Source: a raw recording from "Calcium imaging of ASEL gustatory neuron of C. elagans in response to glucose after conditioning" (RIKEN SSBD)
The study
Adult worms were fed overnight on NaCl-free plates with 100 mM glucose (conditioned) or without it (naive), then held in a microfluidic device while glucose at the nose was stepped down and back up. The collection covers naive wild type (control), conditioned wild type and conditioned unc-13(e51), a mutant defective in synaptic transmission.

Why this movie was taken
It is one of several recordings of conditioned wild-type worms. It shows the head of one adult with the FRET calcium indicator YC2.60 in ASEL. Panels show the same field: left CFP, middle YFP (shared grey scale), right YFP/CFP ratio, which rises with calcium (blue 1.6 or less, through cyan, green and yellow, to red 4.4 or more; brightness follows total fluorescence). 241 frames, about 0.546 s apart, 0 to about 131 s; 0.4 µm per pixel. Glucose starts at 15 mM, drops to 0 mM at about frame 101 (55 s) and returns to 15 mM at about frame 201 (109 s); switch frames are inferred from the protocol. Images are background-subtracted and smoothed, without motion, bleaching or bleed-through correction. Colour at dim edges or in autofluorescent tissue is not a calcium readout; movement and focus change brightness.

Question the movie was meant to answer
Does the YFP/CFP ratio in ASEL change when glucose is removed or returned in a conditioned worm, and if so, when and in which direction?

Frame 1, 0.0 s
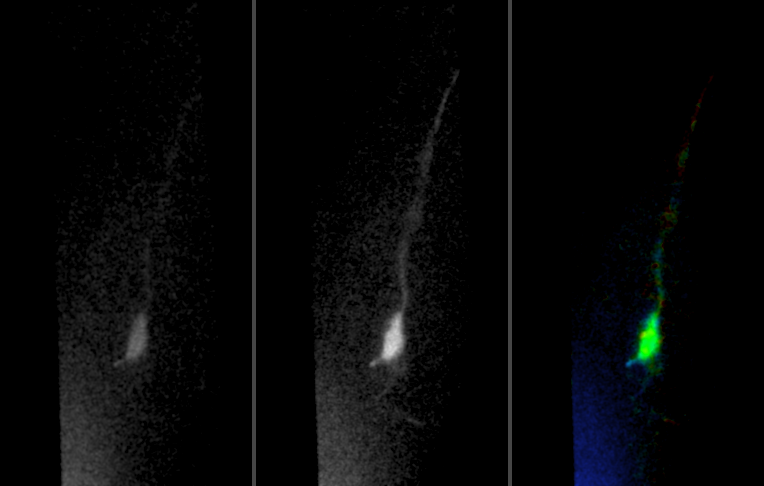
ASEL is the left member of the ASE pair of amphid taste neurons. Its cell body sends a dendrite forward to the nose, where the ciliated ending meets the fluid, and an axon that signals to interneurons in the nerve ring. From other work, ASEL is mainly an ON cell for salt: rising NaCl acts through receptor guanylyl cyclases and cGMP-gated TAX-2/TAX-4 channels to depolarize it and let calcium in. How glucose reaches this cell is less settled, and overnight pairing of glucose with salt-free plates may change its response. Here glucose withdrawal and return will test whether the conditioned neuron reports the fall, the rise or neither.

For now the worm is in 15 mM glucose, with no step due for about 55 s. YC2.60 fills the soma and the dendrite running toward the nose, plus a short process at the rear of the soma, probably the start of the axon. The soma's ratio is near the middle of the scale, roughly 3, so its calcium can be seen to move either way. One frame cannot show whether this is a steady baseline. The dendrite is too dim for a reliable ratio, and the low-ratio haze beside and behind the soma is probably autofluorescent tissue.

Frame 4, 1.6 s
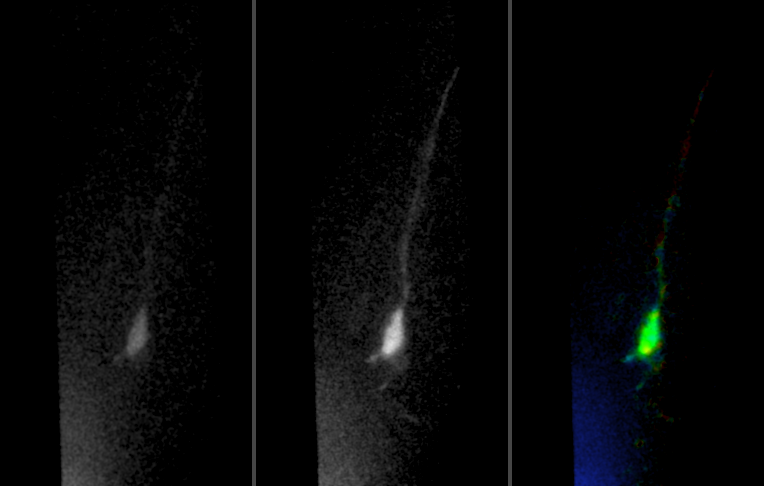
ASEL holds its calcium roughly steady over these 1.6 s of constant 15 mM glucose, as expected of a neuron whose input is not changing. The soma's ratio stays near 3. Its rear end reads slightly higher at 0.5 and 1.1 s and then eases back, which is no more than frame-to-frame flicker; small movements of the head could produce it without any calcium entry. The soma and dendrite do shift slightly toward the nose, so the animal is not completely still.

A steady level need not mean a silent cell: calcium entry through channels and its removal by pumps are probably in balance. The interval is too short to rule out slow drift, and the absolute ratio alone cannot say whether conditioning has raised or lowered the resting level. Besides the short process at the rear of the soma, a finer strand lies farther back; either could be part of the axon's path, and both are too dim for a reliable calcium reading.

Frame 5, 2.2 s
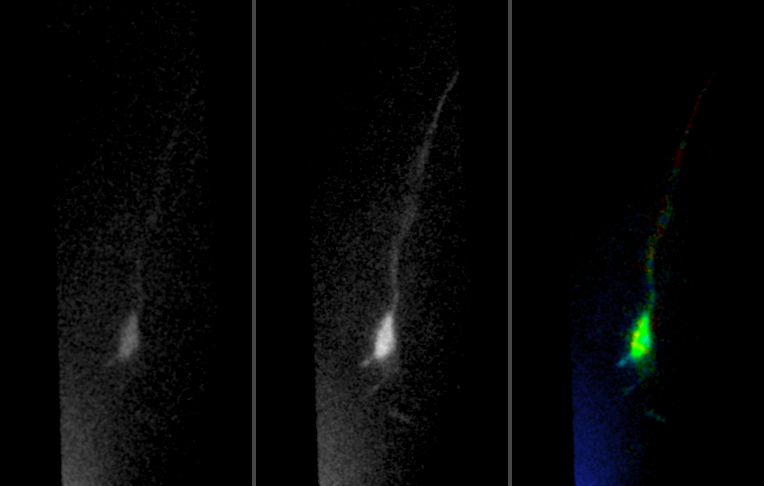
The worm moves its head here, but ASEL's calcium does not clearly change. The soma swings sideways and slightly back from the nose while the dendrite's tip stays almost in place, so the dendrite, nearly straight before, now bends along its length. Body-wall muscle contraction in the incompletely restrained head, probably with some pharyngeal movement, could carry the neuron this way; its processes bend with the surrounding tissue.

The soma's ratio remains near 3. Its slightly higher patch now lies along one flank instead of at the rear, while the opposite flank reads slightly lower. A patch that relocates as the cell moves is better explained by tilt or imperfect overlap of the CFP and YFP images than by local calcium entry. With glucose still at 15 mM, this gives a sense of how much ratio variation movement can produce without a stimulus. The fine strands behind the soma show a little more clearly, probably through a change of focus.

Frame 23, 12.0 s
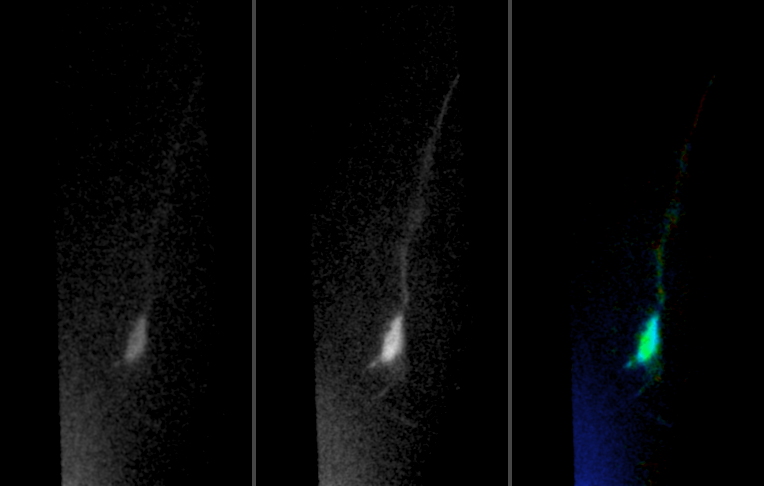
ASEL's calcium does not settle in constant 15 mM glucose. The soma's ratio climbs to about 3.3 at 3.3 s, slides to about 2.5 by 8.7 s, returns to about 3.1 at 10.4 s and is back near 2.5 at 12.0 s. With no scheduled stimulus, and recovery between the dips, this is baseline fluctuation rather than a glucose response; the low final value alone does not show a lasting fall in calcium.

The swings probably reflect real spontaneous changes in calcium entry or synaptic input. CFP and YFP in the soma change in opposite directions, as altered FRET requires, whereas motion or focus would usually brighten or dim both. The soma does sway by several micrometres while the dendrite's tip barely moves, but the rise to 10.4 s and the fall after it come with almost no displacement toward or away from the nose. A related cameleon releases calcium with a time constant near 3 s (PMC4243560), so falls over 2 to 5 s are within such a probe's reach, though true calcium could fall faster.

The steady ratio of the first seconds therefore understated the baseline variation: a response to glucose removal should be larger or longer-lasting than these swings.

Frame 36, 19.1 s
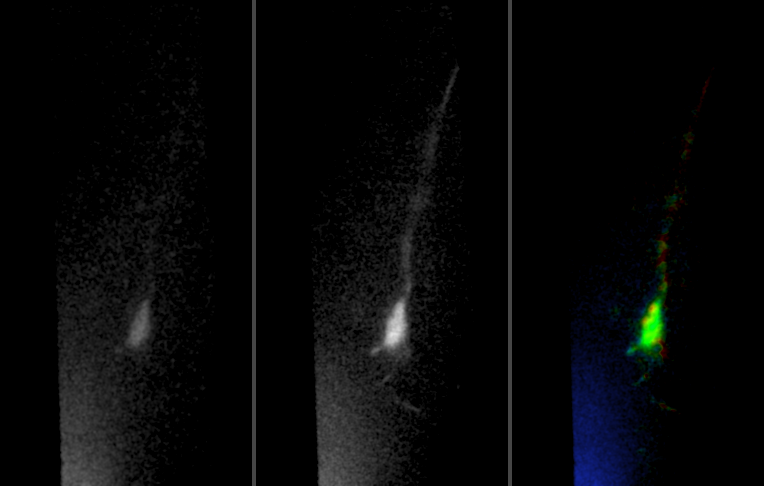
ASEL's calcium signal continues to wander in unchanged 15 mM glucose, first downward and then sharply up. The soma's ratio slips from about 2.5 to 2.2 by 14.7 s, recovers to about 2.4 to 2.5 from 15.3 to 16.9 s, then climbs to about 3.2 by 18.6 s. At 19.1 s most of the soma reads a little over 3, with a higher patch near the dendrite's base.

The rise is probably a spontaneous calcium increase: from trough to peak CFP in the soma dims by about a fifth while YFP brightens by about a tenth, the opposite changes that more FRET produces. The soma also moves toward the nose by several micrometres as the ratio climbs, the dendrite straightens, and a high rim appears along one flank. Movement or poor overlap of the two images may therefore distort the ratio, but neither readily explains opposite changes in total CFP and YFP.

The level reached is close to the earlier peak, about 36 s before the scheduled step. Baseline excursions now span roughly 2.2 to 3.3, so a later glucose response must be judged against that wider range.

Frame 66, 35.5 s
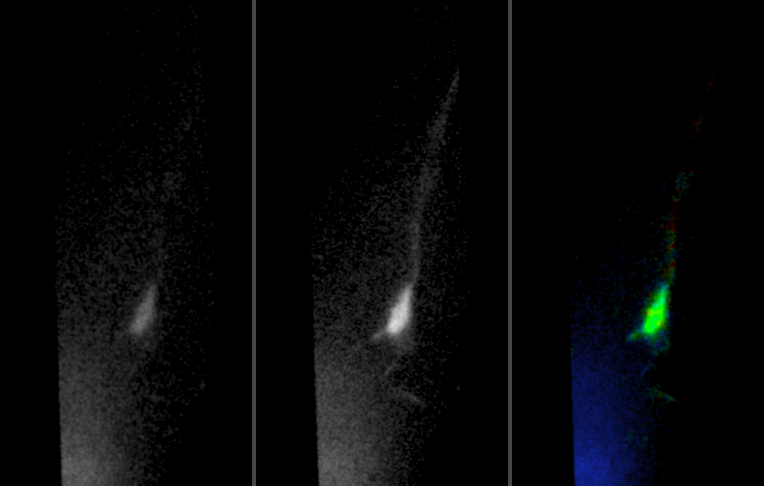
ASEL's calcium signal falls and recovers again with glucose still at 15 mM, so the conditioned neuron shows a recurring, unscheduled fluctuation. The soma's ratio slides from a little over 3 to about 2.7 at 21.8 s and about 2.2 between 25.6 and 28.9 s, partly recovers to about 2.7 near 31 s, dips to about 2.3 at 32.7 s, then returns to about 3 by 34.9 to 35.5 s.

The initial decline is gradual and runs through most of the soma, which shifts by only a few micrometres. CFP brightens by about a quarter while YFP dims slightly. A real calcium fall, with pumps outpacing entry and YC2.60 releasing calcium slowly, is therefore likely. The final rise is also likely to be real: the ratio climbs from 2.3 to 2.9, with CFP dimming and YFP brightening, before the soma makes its main shift toward the nose, and that shift adds almost nothing to the ratio.

The range of about 2.2 to 3.3 holds, roughly 20 s before glucose removal. Any rhythm remains unproven, and a single swing of this size after the step would not establish a glucose response.

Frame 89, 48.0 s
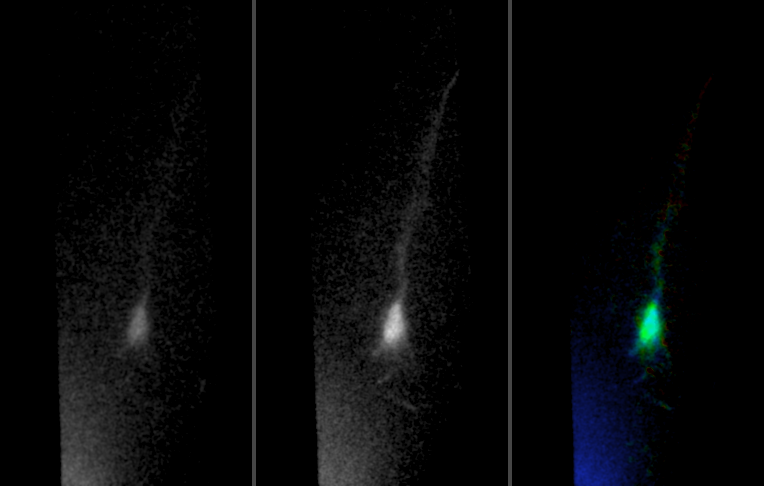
ASEL's calcium signal makes its largest sustained swing so far, still in 15 mM glucose, so the change cannot be assigned to the scheduled step. The soma's ratio climbs from about 3 to roughly 3.4 by 37.1 s, stays high to about 42 s with a maximum near 3.5, then falls to about 2.7 at 43.7 s and about 2.4 at 45.3 s, and is near 2.5 at 48.0 s.

A spontaneous calcium rise followed by clearance fits best: the high level lasts several seconds and spans most of the soma, and much of the fall occurs before the soma changes position appreciably, with CFP brightening and YFP dimming by about a tenth each. The ratio again peaks when the soma lies closer to the nose and stays low as it moves back and turns, so tilt could still add to the swing, or head movement and calcium could vary together. The high rim at 41.5 s probably reflects poor image overlap.

Baseline now spans about 2.2 to 3.5. ASEL is near its lower end only 7 s before glucose removal, so a later rise could be another spontaneous rebound.

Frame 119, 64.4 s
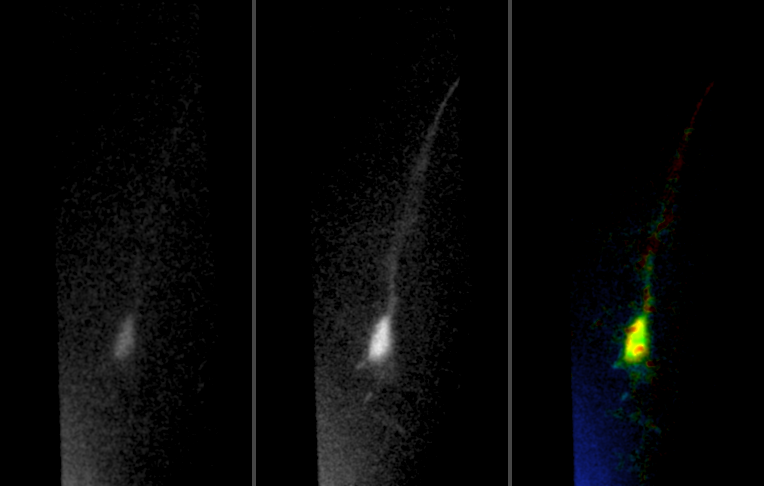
ASEL's calcium jumps as glucose is removed, the first clear candidate response. At 50.8 s the soma's ratio is still within baseline at about 3, and by 53.5 to 54.0 s it is near 2.6. It begins to climb at 54.6 s, the inferred switch frame itself, reaches about 3.8 half a second later and exceeds 4 through most of the soma by 56.2 s, beyond the earlier maximum of about 3.5. It peaks near 4.4 at 57.3 s, where much of the soma is at the top of the scale, so the true peak may be higher.

CFP dims by about 30% while YFP brightens by about 17% and the soma barely moves during the rise, so increased FRET from calcium entry fits far better than tilt or focus. The direction is OFF-like, unlike ASEL's usual ON response to salt. Glucose loss may depolarize ASEL directly or through input from other neurons; this recording cannot tell which.

The ratio stays above 4 to about 62 s, then falls to about 3.6 at 63.3 to 64.4 s with glucose still absent. This probably reflects adaptation and calcium clearance, because most of the fall comes before the soma swings back and sideways. One trial cannot exclude a coincidental spontaneous event.

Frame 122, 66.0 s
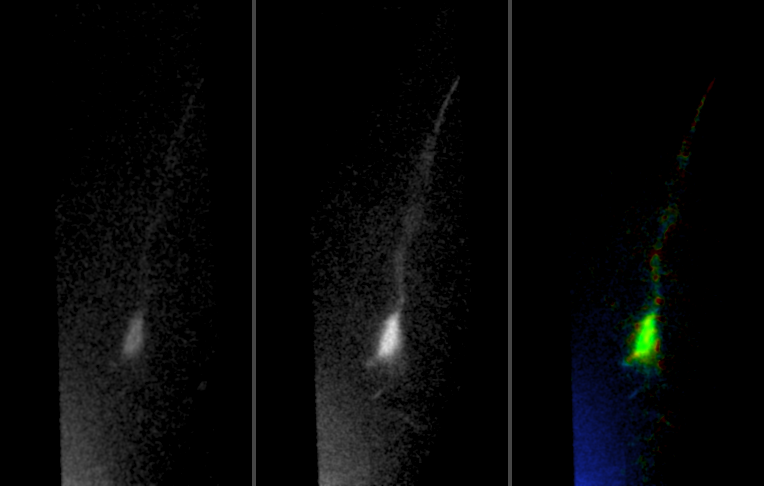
ASEL's calcium signal drops back into its baseline range about 11 s after the inferred switch, with glucose still absent, so the candidate OFF response looks transient rather than sustained. The soma's ratio falls from about 3.6 to 3.2 at 65.0 s and about 2.9 at 65.5 s, then reads about 3.1 at 66.0 s, a final uptick no larger than flicker. Pumps and exchangers are probably removing calcium faster than it enters, as channels close or the input adapts; YC2.60's slow calcium release could make the real decline earlier or steeper than it looks.

The head is moving, so the exact speed is uncertain. The soma first slips back, then swings sideways and toward the nose, yet the ratio ends lower than it began. That differs from the earlier swings, where noseward shifts accompanied higher ratios, so position alone does not explain the decline. The high spots at the soma's edges change place between frames and probably reflect poor image overlap.

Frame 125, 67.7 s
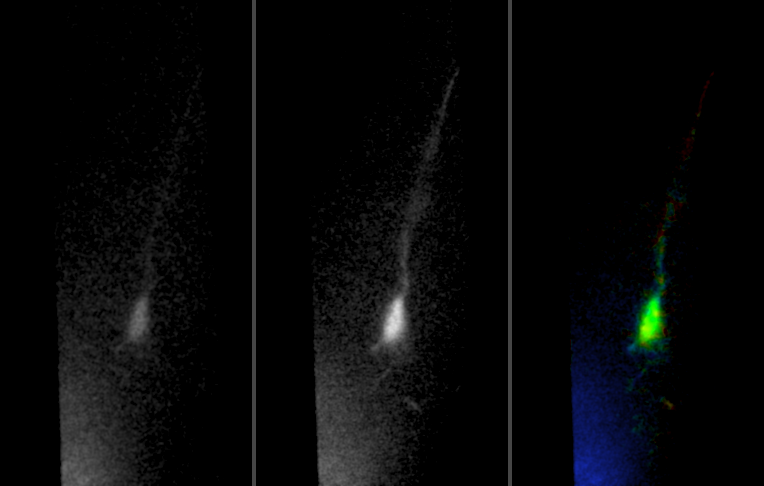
ASEL's calcium signal stops falling and levels off, still without glucose about 12.5 s after the inferred switch. The soma's ratio eases to about 3 at 66.6 s, then reads about 3.1 to 3.2 at 67.1 and 67.7 s, differences no larger than flicker. After the faster drop of the previous few seconds, entry and removal are probably close to balance again. This level lies in the upper part of the pre-step range, so the cell has not undershot. A small residual response, or calcium still leaving YC2.60 slowly, could be holding it there, but baseline wandering would look the same.

The head slides toward the nose by 67.7 s, this time carrying the dendrite's tip forward too, while the dendrite straightens. The ratio hardly changes during this shift, which weakens the idea that noseward movement alone produces large rises. However, a slow calcium fall could be masked by a motion-related gain.

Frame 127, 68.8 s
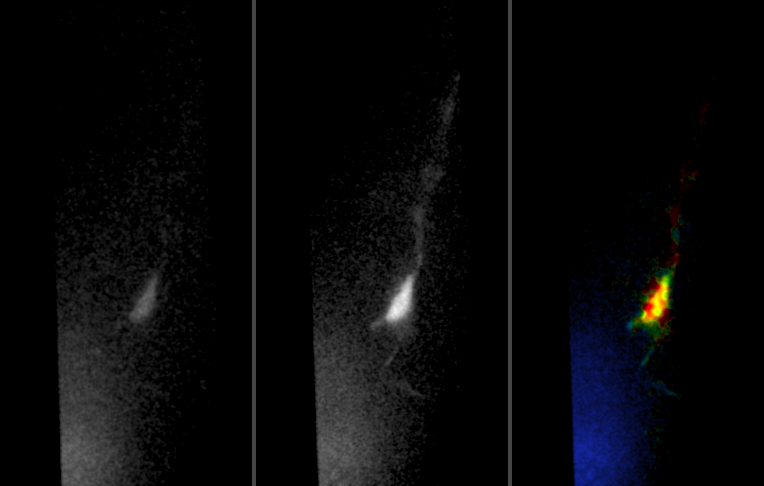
ASEL's calcium signal surges again about 14 s after the inferred glucose removal, so the neuron had not simply adapted back to rest. The soma's ratio rises from about 3.1 to 3.6 at 68.2 s and about 4 at 68.8 s, above the pre-step maximum of about 3.5 and close to the first peak. CFP dims in the soma while YFP stays bright, as expected if new calcium entry increases FRET in YC2.60. Renewed depolarization is plausible, either from continued low-glucose drive that makes the cell fire in bouts or from input by other neurons.

This rise is less secure than the first. The soma moves toward the nose and tilts while the dendrite bends, and the patchy high and low flanks at 68.8 s suggest poor image overlap. The change at 68.2 s, though, already spans most of the soma after only a small shift. My earlier reading of a single transient response now looks premature, and a second peak without a new step makes coincidental spontaneous activity harder to dismiss.

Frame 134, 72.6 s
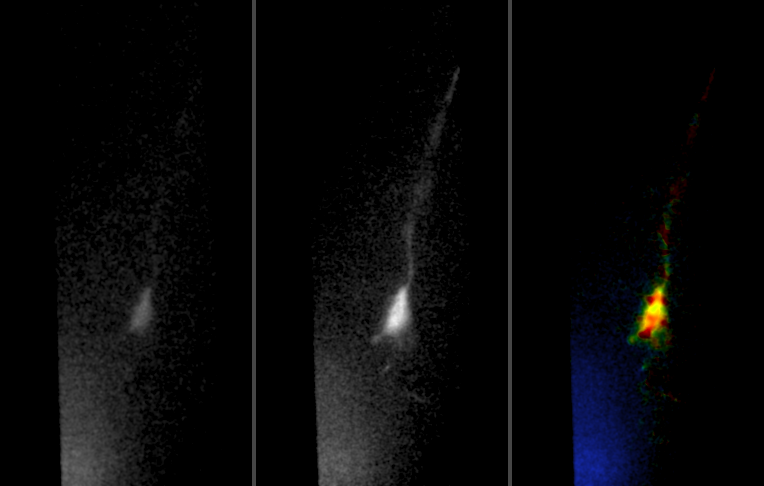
ASEL's second calcium rise holds for about 4 s, so it is a sustained elevation rather than a one-frame flicker, with glucose still absent about 17 s after the inferred switch. The soma's ratio reaches its highest level of this bout, a little above 4, at 69.9 s, stays near 4 through 71.5 s, and eases to about 3.8 by 72.6 s. Calcium entry is probably keeping up with removal, with the final easing an early sign of clearance, though slow release from YC2.60 would prolong the plateau and the decline is barely larger than flicker.

The high level now spans most of the soma and persists as the cell slips back from the nose and the dendrite straightens. That makes the noseward shift and tilt a weaker explanation for the second rise than I suggested at 68.8 s. The fine strands behind the soma fade, so focus is still changing. Two bouts above the pre-step range support greater activity without glucose, but do not prove that its removal caused both.

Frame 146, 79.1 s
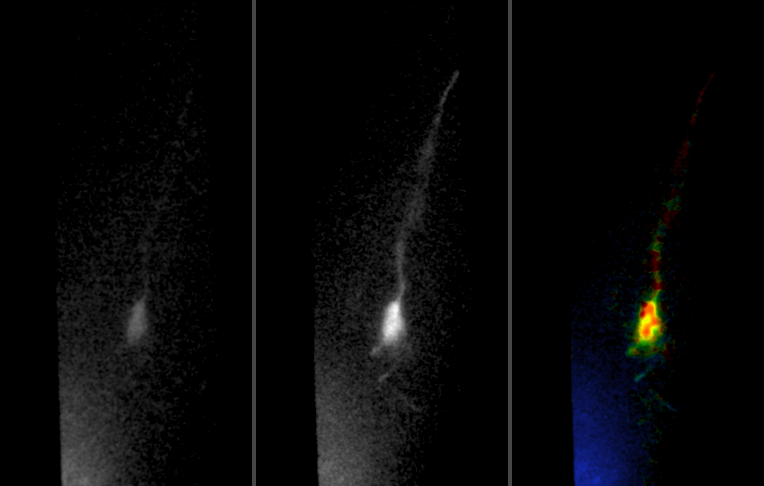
ASEL keeps its calcium high throughout this interval, so the second bout is now a plateau of about 11 s, still without glucose about 24 s after the inferred switch. The soma's ratio stays between about 3.8 and 4.1, with about 3.9 at 73.7 s, 4.0 at 75.9 s and 3.9 at 79.1 s, differences no larger than flicker. The easing at 72.6 s was therefore not the start of clearance, as I suggested.

Slow release from YC2.60 alone cannot easily explain this, because after the first peak the same probe reported a fall from about 4 to 3 within roughly 4 s. Calcium entry is probably continuing, through sustained depolarization or repeated input too fast for the probe to separate.

The soma sways and ends slightly farther from the nose, with the dendrite bent, yet the ratio stays above the pre-step range. Position is thus a poor explanation for the plateau. The patches that change place within the soma are probably noise or imperfect image overlap. A lasting OFF-type elevation interrupted by a dip now fits better than a brief transient, though a spontaneous change of state remains possible.

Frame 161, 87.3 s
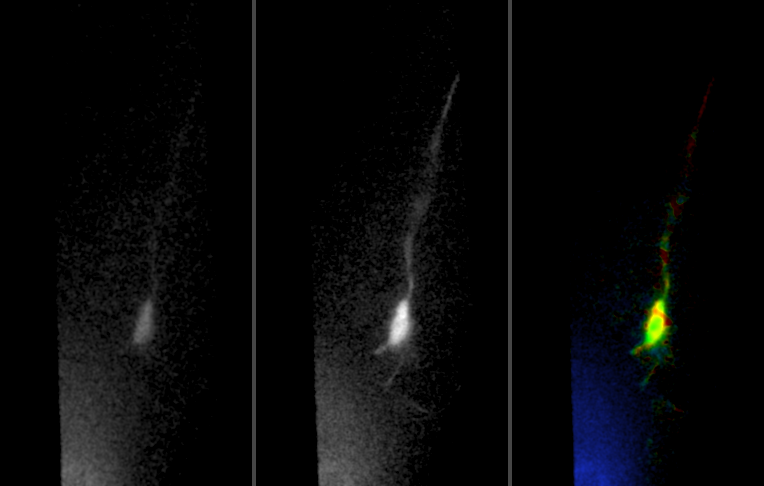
ASEL's long second calcium bout weakens but does not end while glucose is still absent, about 32 s after the inferred switch. The soma's ratio holds near 4 through 84.0 s, dips to about 3.6 at 85.1 s, is briefly back near 4 at 85.7 s, then eases to about 3.5 from 86.2 to 87.3 s. That is only the very top of the pre-step range, so the elevation has now lasted about 19 s without returning to baseline.

Calcium entry has probably weakened, through adaptation or fading input, so pumps and exchangers slightly outpace it. The soma's CFP brightens, as lower FRET predicts, but YFP dips only briefly. The soma also swings sideways by about 4 µm at the step down and the strands behind it sharpen, so movement and focus may contribute; the steady level over the last 1 s makes one-frame flicker unlikely.

The easing begins without a scheduled glucose change, so it cannot be a response to glucose return. Calcium that varies while glucose stays absent argues against a fixed, steady signal of its absence.

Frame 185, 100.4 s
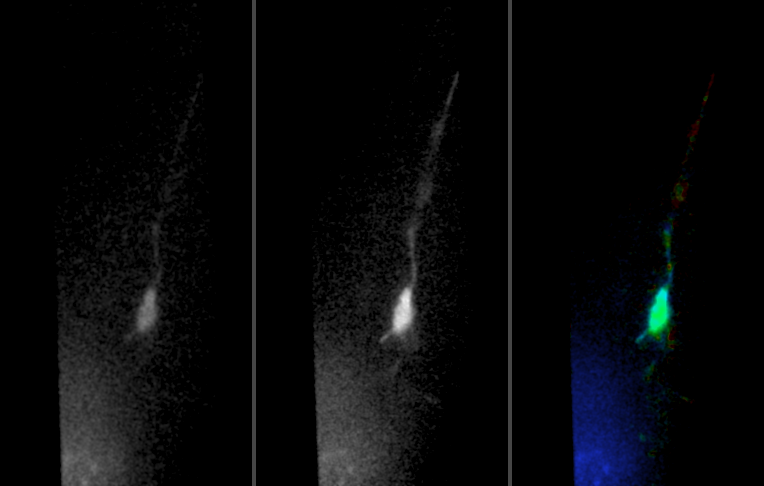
ASEL's long second bout ends, and its calcium then swings in shorter bouts, with glucose still absent. The soma's ratio climbs from 3.5 back to about 3.9 between 89.5 and 90.6 s, about 22 s after the bout began, then falls to about 2.7 by 93.9 s and 2.6 by 94.5 s, the first return well inside the baseline range since the bout began. It jumps to about 3.9 at 96.6 s, then falls through 3.3 to about 2.6 by 100.4 s. Rises within about 2 s and falls over about 4 s would suit brief calcium entry followed by pumping out and slow release from YC2.60.

CFP dims at each peak and brightens at each trough while YFP changes by up to about a tenth in the opposite direction, and the soma barely moves through 96.1 s, so real calcium changes are likely. The soma then shifts noseward as the ratio falls, opposite to the early pattern.

The peaks exceed the pre-step range and the troughs lie inside it. Because the signal is already falling about 9 s before glucose returns, a low level afterward would not by itself show suppression by glucose.

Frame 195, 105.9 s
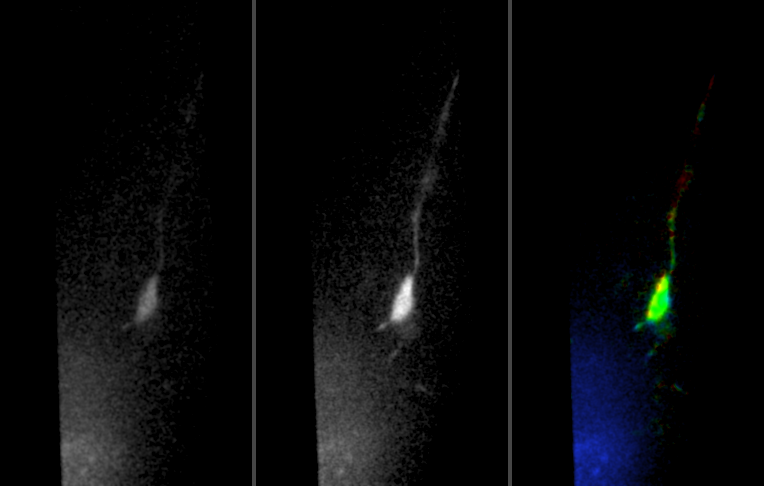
ASEL shows another brief calcium bout with glucose still absent, its fall under way about 3 s before the inferred return. The soma's ratio first keeps sliding, from about 2.6 to 2.3 by 102.6 s, near the floor of the pre-step range. It then climbs to about 3.1 at 103.1 s and about 3.7 by 104.8 s, and drops to about 3.1 by 105.9 s.

The rise spans the soma, CFP dims while YFP brightens, and the cell hardly moves, so calcium entry is a better explanation than motion. The soma shifts noseward only as the ratio falls, so the speed of that fall is less certain; the high edge then is probably poor image overlap.

Peaks near 90, 96.6 and 104.8 s could reflect repeated depolarization, intrinsic or driven by other neurons, but three peaks do not establish a rhythm. The latest is a little lower than the two before it. Because this fall again precedes glucose return, suppression by glucose would have to show as bouts that stop or shrink further, not as one decline.

